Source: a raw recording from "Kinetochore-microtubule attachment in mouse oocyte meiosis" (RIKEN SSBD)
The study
The authors ask how the stability of attachments between kinetochores and spindle microtubules is regulated in time and space during meiosis I in mouse oocytes, examining kinases, a phosphatase and the kinetochore protein BubR1.

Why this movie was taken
It is one of a set of oocytes expressing mEGFP-BubR1, either wild type or a mutant (the archive names 3A), presumably for comparison. Which version this oocyte had is not recorded; the file name contains "BubR1-CAD", which is not explained. Left: confocal fluorescence, maximum projection of 17 planes 1.5 µm apart; green is mEGFP-BubR1, magenta is H2B-mCherry (chromosomes). Right: transmitted light, middle plane only. Field 30 µm, 0.068 µm per pixel. 65 frames, about 15 min apart, 0 to 958.5 min; 17 are missing and black. The stage at the first frame and any treatment are not recorded. Whole-field jumps are probably the microscope re-centring. Images are smoothed, gamma 0.8, with contrast fixed per channel for this movie, so a weak channel may show mostly background; bleaching is uncorrected. The projection removes depth.

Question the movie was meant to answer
Where is BubR1 signal relative to the chromosomes, and how do both change over time?

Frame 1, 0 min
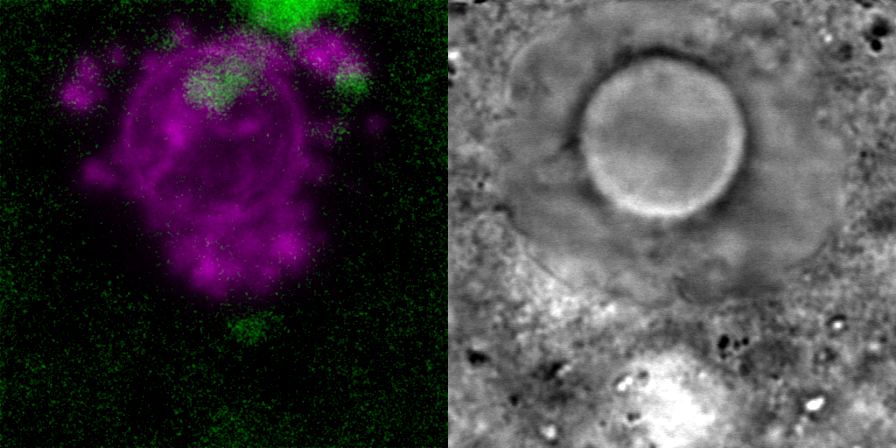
The oocyte is still in prophase I arrest. Its germinal vesicle, about 22 µm across, is intact, with a smooth boundary against granular cytoplasm and an 11 µm nucleolus inside. H2B-mCherry shows chromatin ringing the nucleolus and clumped beside it, resembling the "surrounded nucleolus" arrangement that in other work marks fully grown, meiotically competent oocytes.

When arrest ends, Cdk1 activation normally breaks down the nuclear envelope and condenses the chromosomes into 20 bivalents. Microtubules then build a spindle without centrosomes, and kinetochores attach over several hours, often wrongly at first. BubR1 at kinetochores serves the spindle checkpoint and recruits the phosphatase PP2A-B56, which opposes Aurora kinases and so favours stable attachment. Once attachments satisfy the checkpoint, APC/C triggers separation of homologues and polar body extrusion. The movie can show where this BubR1 version goes relative to chromosomes, but attachments themselves are unlabelled.

mEGFP-BubR1 forms no kinetochore-like foci yet. Its weak, grainy signal is sparser over much of the nucleus than in the surrounding cytoplasm, consistent with nuclear exclusion, though it is close to noise. The few diffuse patches, brightest at the nuclear edge, do not follow the chromatin; they may be cytoplasmic accumulations or autofluorescence, and the projection hides their depth.

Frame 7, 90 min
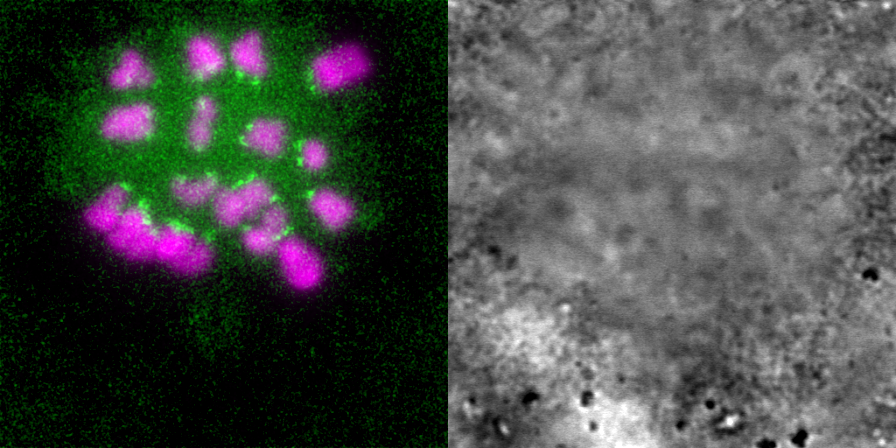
The oocyte has resumed meiosis and reached early prometaphase I. Its nuclear boundary and nucleolus, intact at 15 min, are gone by 30 min, probably through Cdk1-driven disassembly. Chromatin is then a ragged, condensing mass, and by 60 min it has compacted into separate, H2B-bright bivalents, too overlapped in projection to count all 20.

mEGFP-BubR1 shows no clear foci at 30 min but decorates the bivalents with small, often paired spots by 60 min. This version can therefore load onto kinetochores, as expected while attachments are absent or immature.

From 60 to 90 min the bivalents spread outward around a central space, with most foci facing inward. In other mouse oocytes, a growing ball of microtubules pushes chromosomes to its surface; that probably explains this, though microtubules are unlabelled. Several bivalents have their visible foci on the same inner side, suggesting they are not yet bioriented. Diffuse BubR1 fills this granule-poor region, perhaps enriched around the forming spindle.

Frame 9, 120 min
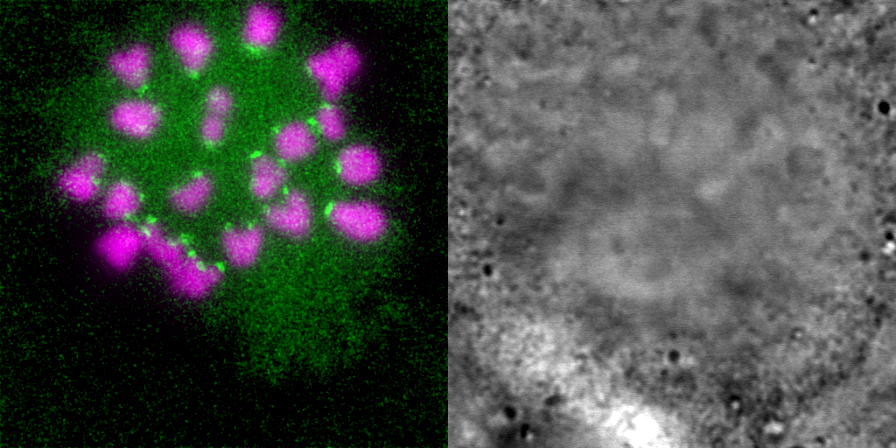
The oocyte is still in prometaphase I, and its bivalents continue to spread over the surface of a growing central mass. The chromosome group widens from about 20 to 22 µm, and tightly packed bivalents resolve into individuals, most of them visible but still no plate. Continued microtubule growth probably drives this.

mEGFP-BubR1 stays on kinetochores, with no sign of loss. Its foci remain mostly on the inward sides of the bivalents, including a row along the still-crowded cluster, so many pairs of homologous kinetochores probably still face the same microtubule mass. One interior bivalent is dumbbell-shaped, with only faint signal near its ends; it may be stretched between opposing pulls, but one example in projection does not show biorientation.

Diffuse BubR1 also bulges outward through a gap in the chromosome shell, a faint patch at 90 min that grows into a broad lobe by 120 min. This could be spindle material or granule-poor cytoplasm extending beyond the chromosomes; without a microtubule label, neither is established.

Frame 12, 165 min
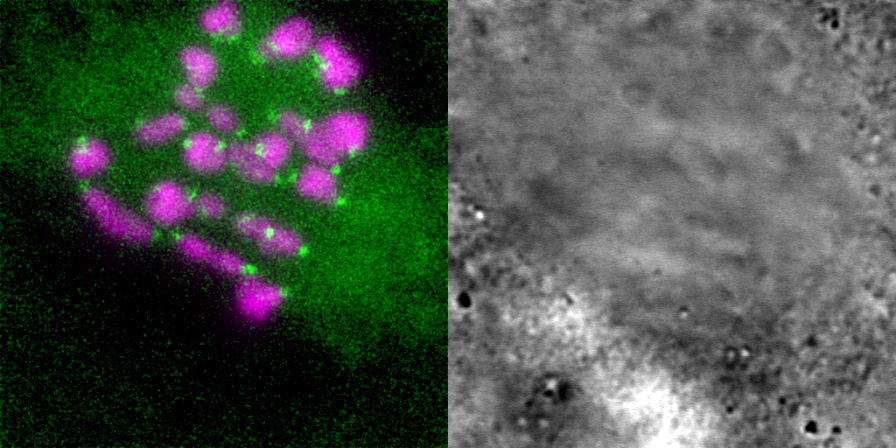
The spindle is probably becoming bipolar, and some bivalents now seem to be pulled from both sides, although the oocyte remains in prometaphase I. By 150 min a few bivalents along one edge have elongated. By 165 min at least three there lie nearly parallel, each about 5 µm long, and some carry mEGFP-BubR1 foci at or near opposite ends. That is how homologous kinetochores pulled toward opposite poles would look, and it is stronger evidence for biorientation than the single dumbbell at 120 min. Faint streaks in transmitted light run roughly along the same axis, perhaps spindle fibres.

The others lag: several remain rounded with paired foci on one face, though some may be seen end-on. Bivalents also reappear across the central space, open at 150 min, but no plate has formed.

Diffuse BubR1 now flanks the chromosomes on two opposite sides, favouring spindle-associated material over a one-sided bulge. Kinetochore foci persist even on stretched bivalents, so tension, if present, has not yet removed this BubR1.

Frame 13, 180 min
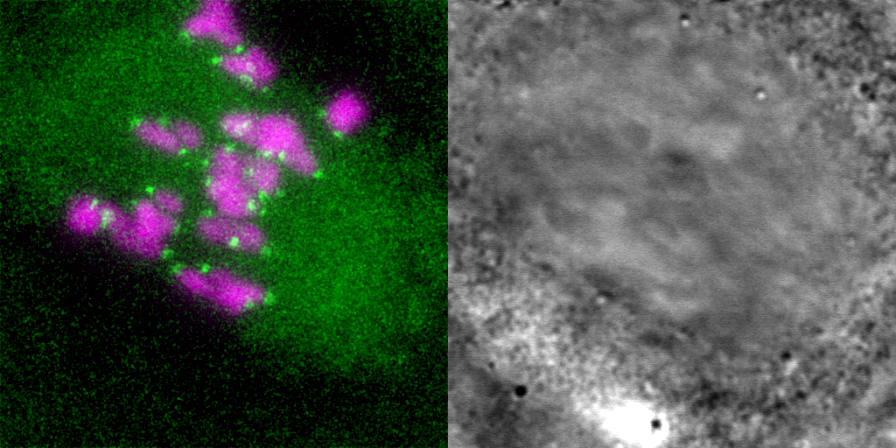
The bivalents are starting to congress: forces from a bipolar spindle are probably drawing them toward its middle. Scattered across the central mass at 165 min, most now lie in a loose, irregular band between the two lobes of diffuse mEGFP-BubR1, both largely free of chromosomes. This arrangement strengthens the reading of the lobes as spindle halves, though microtubules remain unlabelled.

More bivalents now lie roughly along the line joining the lobes, with several carrying BubR1 foci at or near opposite ends, so biorientation is probably spreading beyond the first few at the edge. It is incomplete: one rounded bivalent sits apart, beside one lobe, with both visible foci facing inward, and another at the opposite edge of the group also lags. Their homologous kinetochores may still be pulled toward the same side.

Kinetochore BubR1 persists in the band and on these laggards. Alignment has therefore begun without obvious BubR1 loss, although focus brightness varies and overlap prevents matching individual kinetochores between frames.

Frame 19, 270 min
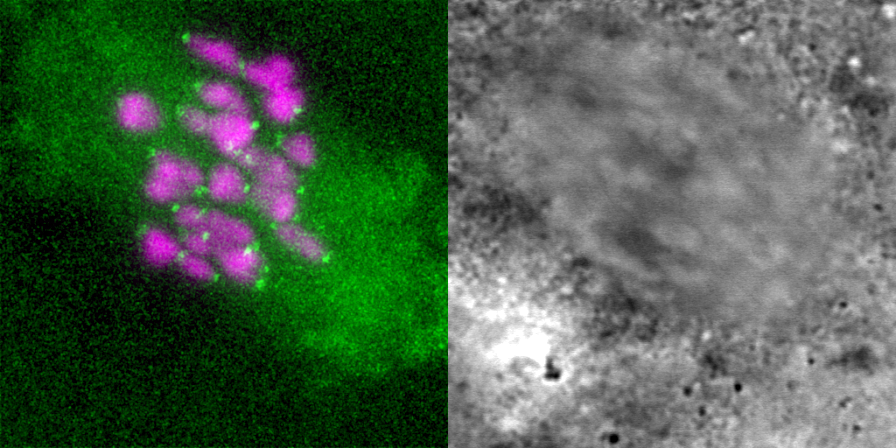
The oocyte is gathering its bivalents more tightly between the spindle halves, but it still lacks a true metaphase plate. The chromosome group, more than 20 µm long at 180 min and running out of view, is about 15 µm long by 270 min. Its sides are drawing in, probably because the spindle is narrowing as it becomes more clearly bipolar.

Most of the alignment appears by 225–240 min, when many bivalents lie parallel to the line joining the lobes, several with mEGFP-BubR1 foci at or near both ends. Biorientation has therefore probably spread. Between 240 and 270 min there is no clear tightening: the band stays broad, and one rounded bivalent sits apart beside a lobe while another extends toward the opposite lobe. Fewer look elongated at 270 min, which could reflect spindle tilt or bivalents reorienting.

BubR1 foci persist on many aligned bivalents as well as scattered ones, so alignment has not stripped this version from kinetochores. The homologues show no separation.

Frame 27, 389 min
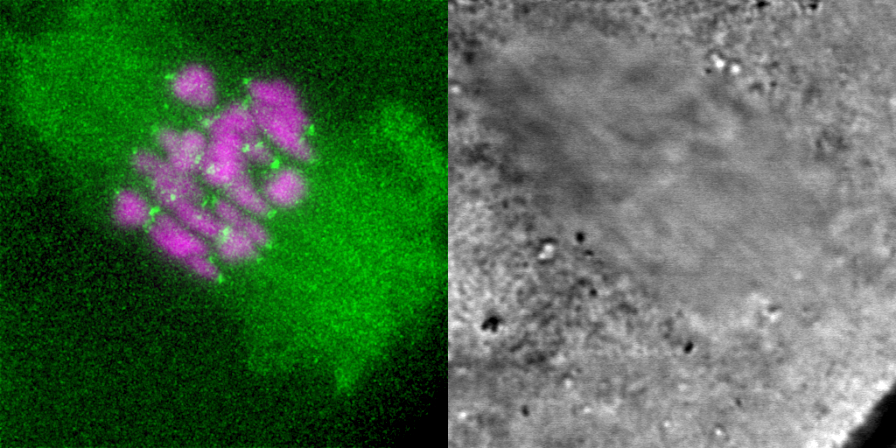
The spindle is correcting its last gross misplacements and bringing the bivalents close to a metaphase plate. Along the spindle axis their spread fluctuates between about 15 and 19 µm through 344 min, largely because one bivalent stays stranded beside a lobe, then falls to 12 µm by 374 min when that bivalent reaches the edge of the group. It now has mEGFP-BubR1 foci on more than one side, so it may have gained a link to the far pole. Other rounded bivalents still sit at the margins, and alignment remains imperfect.

The oocyte's edge comes into view beyond one lobe from 315 min, but the centre of the chromosome group stays about 20–22 µm from it through 389 min, so spindle migration is not yet shown. In other mouse oocytes, actin nucleated around the spindle moves it toward the cortex (PMC6959240).

Kinetochore BubR1 persists on the aligned bivalents, and homologues have not separated. The diffuse lobes brighten, perhaps through continued protein synthesis or greater spindle accumulation.

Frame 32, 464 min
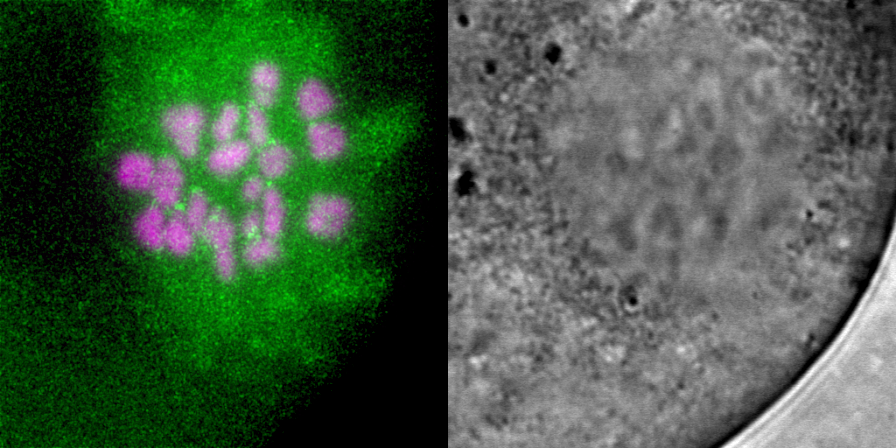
The oocyte has reached a recognisable metaphase plate while its spindle approaches the cortex. By 434 min the bivalents' spread along the spindle axis has fallen from about 12 to 7–8 µm. mEGFP-BubR1 foci line both faces of the plate, as expected if homologous kinetochores are pulled toward opposite poles; the earlier marginal bivalents have mostly joined. The group's centre, about 20 µm from the oocyte edge at 389 min, is about 17 µm away at 434 min and 15 µm at 449 min, and one diffuse lobe now abuts the cortex, which supports spindle migration. At 449 min the plate is slightly looser.

The abrupt change at 464 min is probably the spindle or oocyte turning, so that the plate is seen obliquely. About 20 bodies, matching the bivalent number, fill a disc roughly 15 µm across, close to the plate's earlier length. Many are still elongated side by side, along an axis turned by about 45°, but look about 3 rather than 5 µm long, as foreshortening would produce. Two separated sets could overlap in this view, so anaphase is not strictly excluded, but nothing directly shows it.

Detectable BubR1 foci drop from more than 20 to about 8. Some BubR1 may be leaving kinetochores, but the new orientation and depth could also hide foci.

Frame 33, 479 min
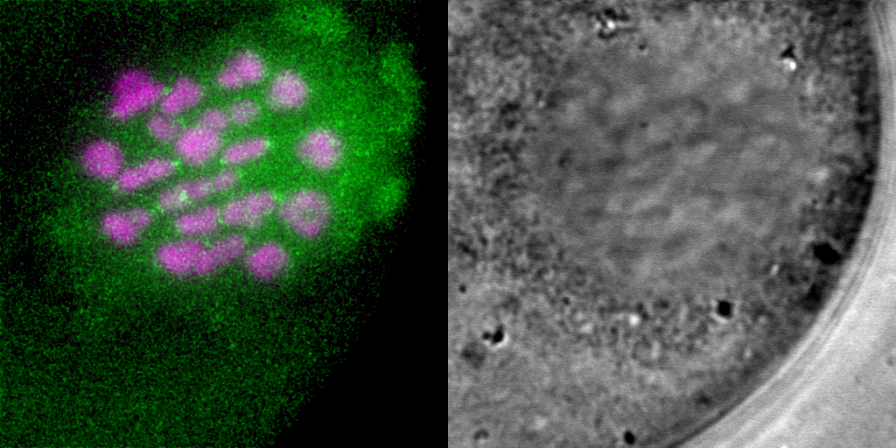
The oocyte still looks pre-anaphase, and its spindle goes on turning. About 20 chromosome bodies remain, with no doubling or two separating groups, spread over roughly 15–18 µm. Inner bivalents are elongated and nearly parallel, some with mEGFP-BubR1 foci at or near their ends, which suggests tension along an axis lying partly in the image plane. That shared axis has turned by roughly 70° since 464 min, and streaks in transmitted light now follow it, so the spindle, or the whole oocyte, has probably rotated.

Several rounded bivalents sit around the rim; they may be seen end-on or lack balanced pulling. In other mouse oocytes with incompletely bipolar spindles, inner bivalents stretch while outer ones do not (PMC12457643), so the pattern could be real. A tilted spindle could explain the spread, but real loosening of the plate is not excluded.

BubR1 foci persist but remain few and faint. Diffuse BubR1 is now strongest on the cortical side, including patches near the oocyte edge.

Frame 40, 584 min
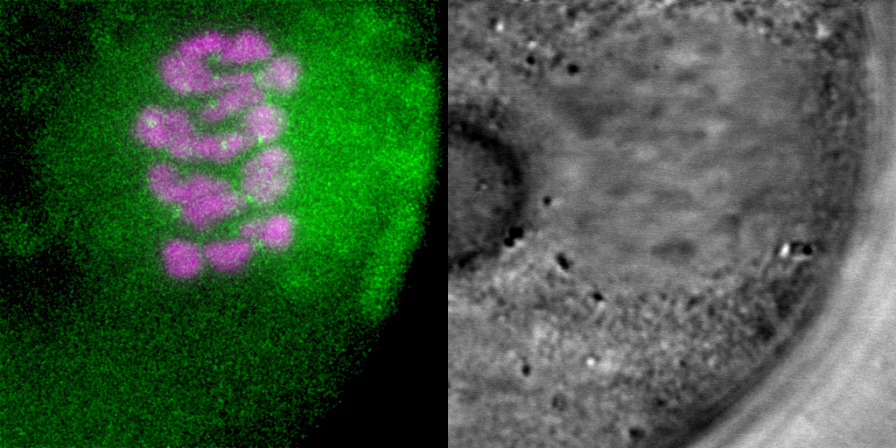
The spindle now presents its bivalents as a band facing the cortex, but this band is looser than the earlier plate. Along the pole-to-cortex axis their spread falls from about 17 to 11–12 µm between 479 and 509 min, then stays at 10–12 µm through 584 min, against 7–8 µm at 434 min. The fast recovery suggests that much of the 479-min spread came from spindle tilt, though real congression could contribute. Elongated bivalents look about 4 µm long, against 5 µm in the plate, so either tilt persists or they are stretched less. Rounded bivalents at both margins suggest that balanced pulling is still incomplete. Homologues have not separated, and the group stays about 13–15 µm from the oocyte edge, so it moves no closer to the cortex.

mEGFP-BubR1 foci partly recover at 494–539 min, to about 14–18 detectable ones against more than 20 in the plate, so the fading at 464 min was not all permanent loss. By 584 min fewer than 10 stand out, though brighter diffuse BubR1 may mask others.

Diffuse BubR1 strengthens on the cortical side, and its edge patches become a subcortical band, perhaps in organelle-poor cytoplasm.

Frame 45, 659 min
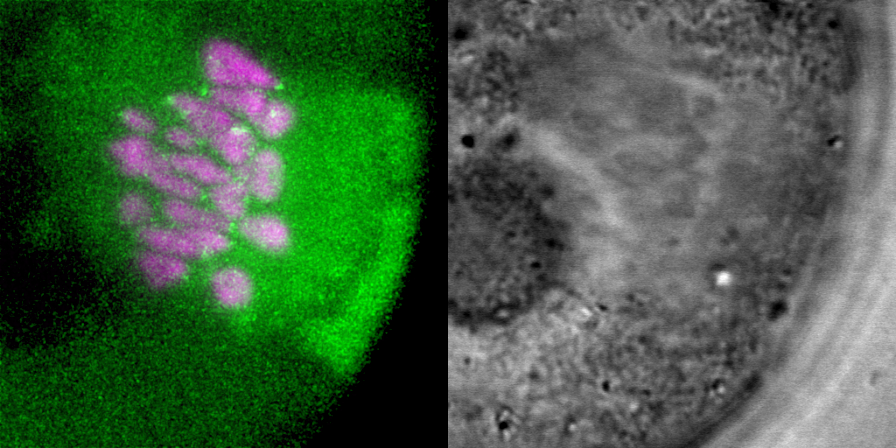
The oocyte remains in meiosis I with its homologues together, about 10.5 h after nuclear breakdown. Two other oocytes of this set separated their homologues about 5–6 h after breakdown, so this one is clearly delayed or arrested. Their BubR1 versions are also unrecorded, and imaging stress or extra BubR1 could still affect timing.

The spindle probably turns by about 25–35°. At 599 min its bivalents form neat rows pointing toward the cortex, but from 629 min they slant together, and by 659 min oblique streaks appear in transmitted light. Their shared elongation suggests that many are still under tension. They do not congress further: spread along their common axis stays about 11–14 µm, and the group is loosest at 659 min, when rounded bivalents lie apart on its cortical side. About 20 bodies remain, with no two separating sets.

mEGFP-BubR1 foci persist, with under 10 detectable at 599–629 min and about 14 by 659 min, several at bivalent ends, so their dimming at 584 min was not all lasting loss. This fits unresolved attachments, but does not establish checkpoint activity. Subcortical BubR1 breaks into patches and rejoins, while the chromosomes come no closer to the cortex.

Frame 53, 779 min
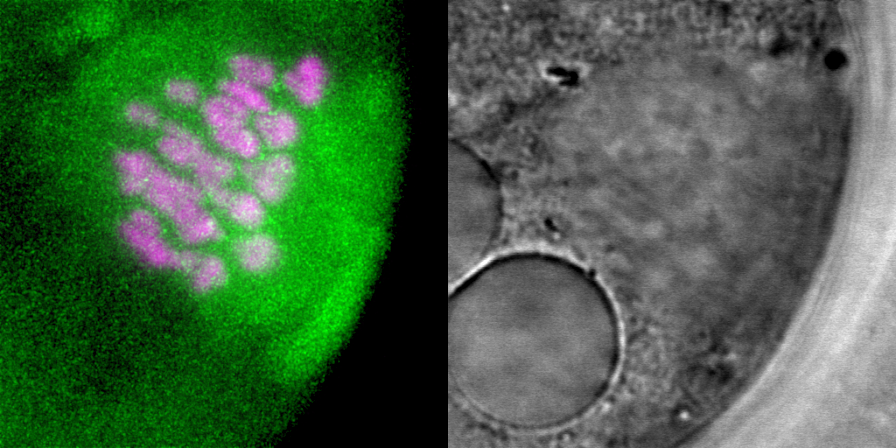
The oocyte is still held in meiosis I about 12.5 h after nuclear breakdown, which strengthens the case for delay or arrest. Roughly 20 H2B-bright bodies remain, with no two separating sets and no polar body bulge.

The bivalents keep a parallel slant, which suggests that many remain under opposed pulling. Their axis wavers by about 10–15° without turning steadily further. Instead, the band they form swings by about 15° between 749 and 779 min, ending more nearly square to that axis, so the chromosome group is probably realigning within a spindle that had already turned. Spread along the axis stays about 12–14 µm. Rounded bivalents persist on the cortical side; one elongated at 659 min looks rounded from 674–704 min, through lost tension or a changed view. The group's centre comes about 2 µm closer to the oocyte edge, to 12–13 µm, through slow migration or rotation.

mEGFP-BubR1 foci fluctuate and are few by 779 min. Earlier dimming partly reversed, and blur or diffuse signal could hide them, so this is not yet evidence of checkpoint silencing. Subcortical BubR1 patches merge again into an arc.

Two smooth spheres beside the spindle are probably injected oil droplets, since other oocytes of the set carry them too. The larger stays about 11–12 µm wide, so its sharpening probably reflects focus or rotation, not growth.

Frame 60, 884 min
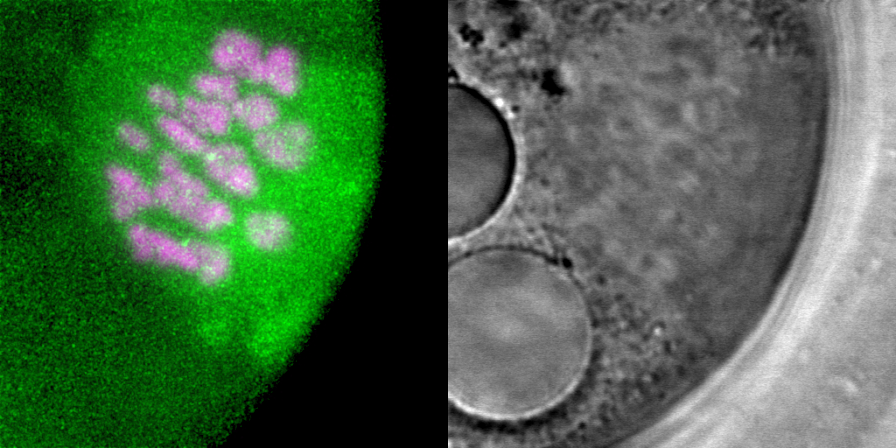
The oocyte remains in meiosis I, now about 14 h after nuclear breakdown. Its roughly 20 H2B-bright bodies do not separate into two sets, and no polar body forms. The spindle is probably still exerting opposing forces, because many bivalents stay elongated and parallel. Overall spread along their shared axis remains about 12–14 µm, so there is little further congression.

At least two rounded bivalents still lie on the cortical side. They look broader and dimmer by 884 min, perhaps from depth blur or an end-on view; swelling or decondensation is less certain. Such stragglers could help sustain checkpoint signalling, but attachment is unlabelled.

Only a few mEGFP-BubR1 foci, mostly fewer than 10, stand out at any time from 794 to 884 min, so kinetochore signal is low but not wholly lost. The subcortical BubR1 arc and its patches, still present at 824 min, largely give way to diffuse signal by 884 min. Across the same 60 min gap in the record, the chromosome group comes about 1.5 µm closer to the oocyte edge, through slight migration or rotation.

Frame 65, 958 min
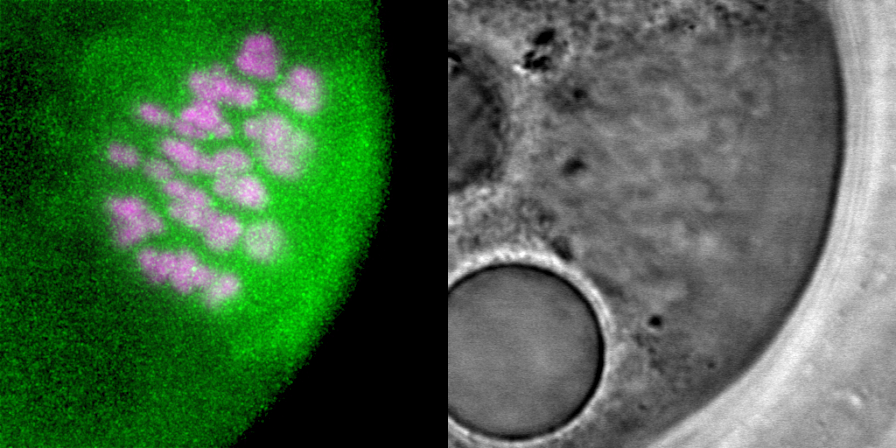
The oocyte ends the movie still in meiosis I, about 15.5 h after nuclear breakdown, so prolonged delay or arrest remains the best reading; two other oocytes of the set separated their homologues after about 5–6 h. About 20 H2B-bright bodies persist without separating into two sets, and no polar body forms. Many bivalents still slant together, suggesting continued opposed pulling, but the group stays about 12–14 µm deep and comes no closer to the cortex.

The broad, dim bivalent on the cortical side seems to enlarge by 958 min mainly because a neighbour comes to overlap it, so this is not evidence of further swelling. Another dim, rounded bivalent remains beside it, still poorly aligned or seen end-on.

mEGFP-BubR1 foci are distinct on some bivalents through 914 min, but at 929 and 958 min they hardly exceed chance noise peaks. This is the low end of a decline from more than 20 foci in the early plate, even though the H2B signal holds steady. Bleaching, depth and masking by diffuse BubR1 remain possible, so checkpoint silencing is not shown. Diffuse BubR1 gathers again into a subcortical band, clearest at 914 min. Without the construct's identity, a matched control or knowledge of treatment, the delay cannot be attributed to this BubR1 version.

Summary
In meiosis I, a mouse oocyte builds a spindle without centrosomes, and homologous kinetochores must attach to opposite poles before the checkpoint permits separation. This oocyte began in prophase arrest and lost its germinal vesicle between 15 and 30 min. Separate bivalents appeared by 60 min and spread around a central mass, probably microtubules, through 120 min. From 165 min some elongated with mEGFP-BubR1 foci at or near opposite ends, suggesting biorientation. They then gathered between two lobes of diffuse BubR1, probably spindle halves, and formed a plate about 7–8 µm deep by 434 min as the spindle approached the cortex. After an abrupt reorientation at 464 min, the bivalents formed a looser, slanting band, mostly 10–14 µm deep, facing the cortex. Tilt may explain part of this looseness. The oocyte showed no homologue separation or polar body through 958 min, about 15.5 h after nuclear breakdown, whereas two other oocytes of the set separated homologues about 5–6 h after breakdown. Prolonged delay or arrest is therefore likely, but its cause is unknown.

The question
The movie partly answers it. BubR1 forms no kinetochore-like foci at 0 or 30 min, then appears as small spots on bivalents by 60 min. The spots mostly face the inner mass at 90–120 min, lie at or near opposite ends of some stretched bivalents from 165 min, and line both plate faces at 434 min. Alignment therefore did not abolish kinetochore BubR1. Detectable foci then decline unevenly: more than 20 at 374–449 min, about 8 at 464–479 min, 14–18 at 494–539 min, 5–16 from 569 to 749 min, mostly fewer than 10 afterwards, and hardly above chance at 929 and 958 min. The H2B signal stays steady, but projection, bleaching and stronger diffuse BubR1 around the spindle and cortex prevent a reliable measure of true loss. In other work the 3A mutant lowers kinetochore PP2A-B56 (PMC12214816), but this movie cannot show attachment stability or the effect of wild type versus mutant.

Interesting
1. Diffuse BubR1 forms a subcortical band that breaks up and re-forms (584–958 min). It could mark organelle-poor cytoplasm excluding yolk or mitochondria, or specific cortical recruitment. The band is clear, but its cause is uncertain. Free mEGFP, an organelle marker and actin disruption would separate these ideas.

2. Rounded bivalents persist at the rim and cortical side while inner neighbours stay elongated and parallel (479–958 min). They may lack balanced pulling and sustain checkpoint signalling, or be seen end-on. Oocytes with too little KIF11 stretch inner but not outer bivalents and delay or block anaphase (PMC12457643), so incomplete spindle bipolarity is one possible cause. Confidence is low to moderate. Tracking in 3D with kinetochore and microtubule labels, fixing cold-treated oocytes, and acutely inhibiting Mps1 would test attachment and checkpoint dependence.

3. The bivalents' shared axis turns by roughly 115–120° in the image between 449 and 479 min and by another 30–40° between 614 and 674 min. The group's centre comes from about 15 to 11–12 µm from the oocyte edge between 629 and 884 min. The spindle may be rotating without completing its placement, or the whole oocyte may be turning. The axis change is fairly secure, but its source is not. Whole-oocyte 3D imaging with spindle and cortical landmarks would decide.

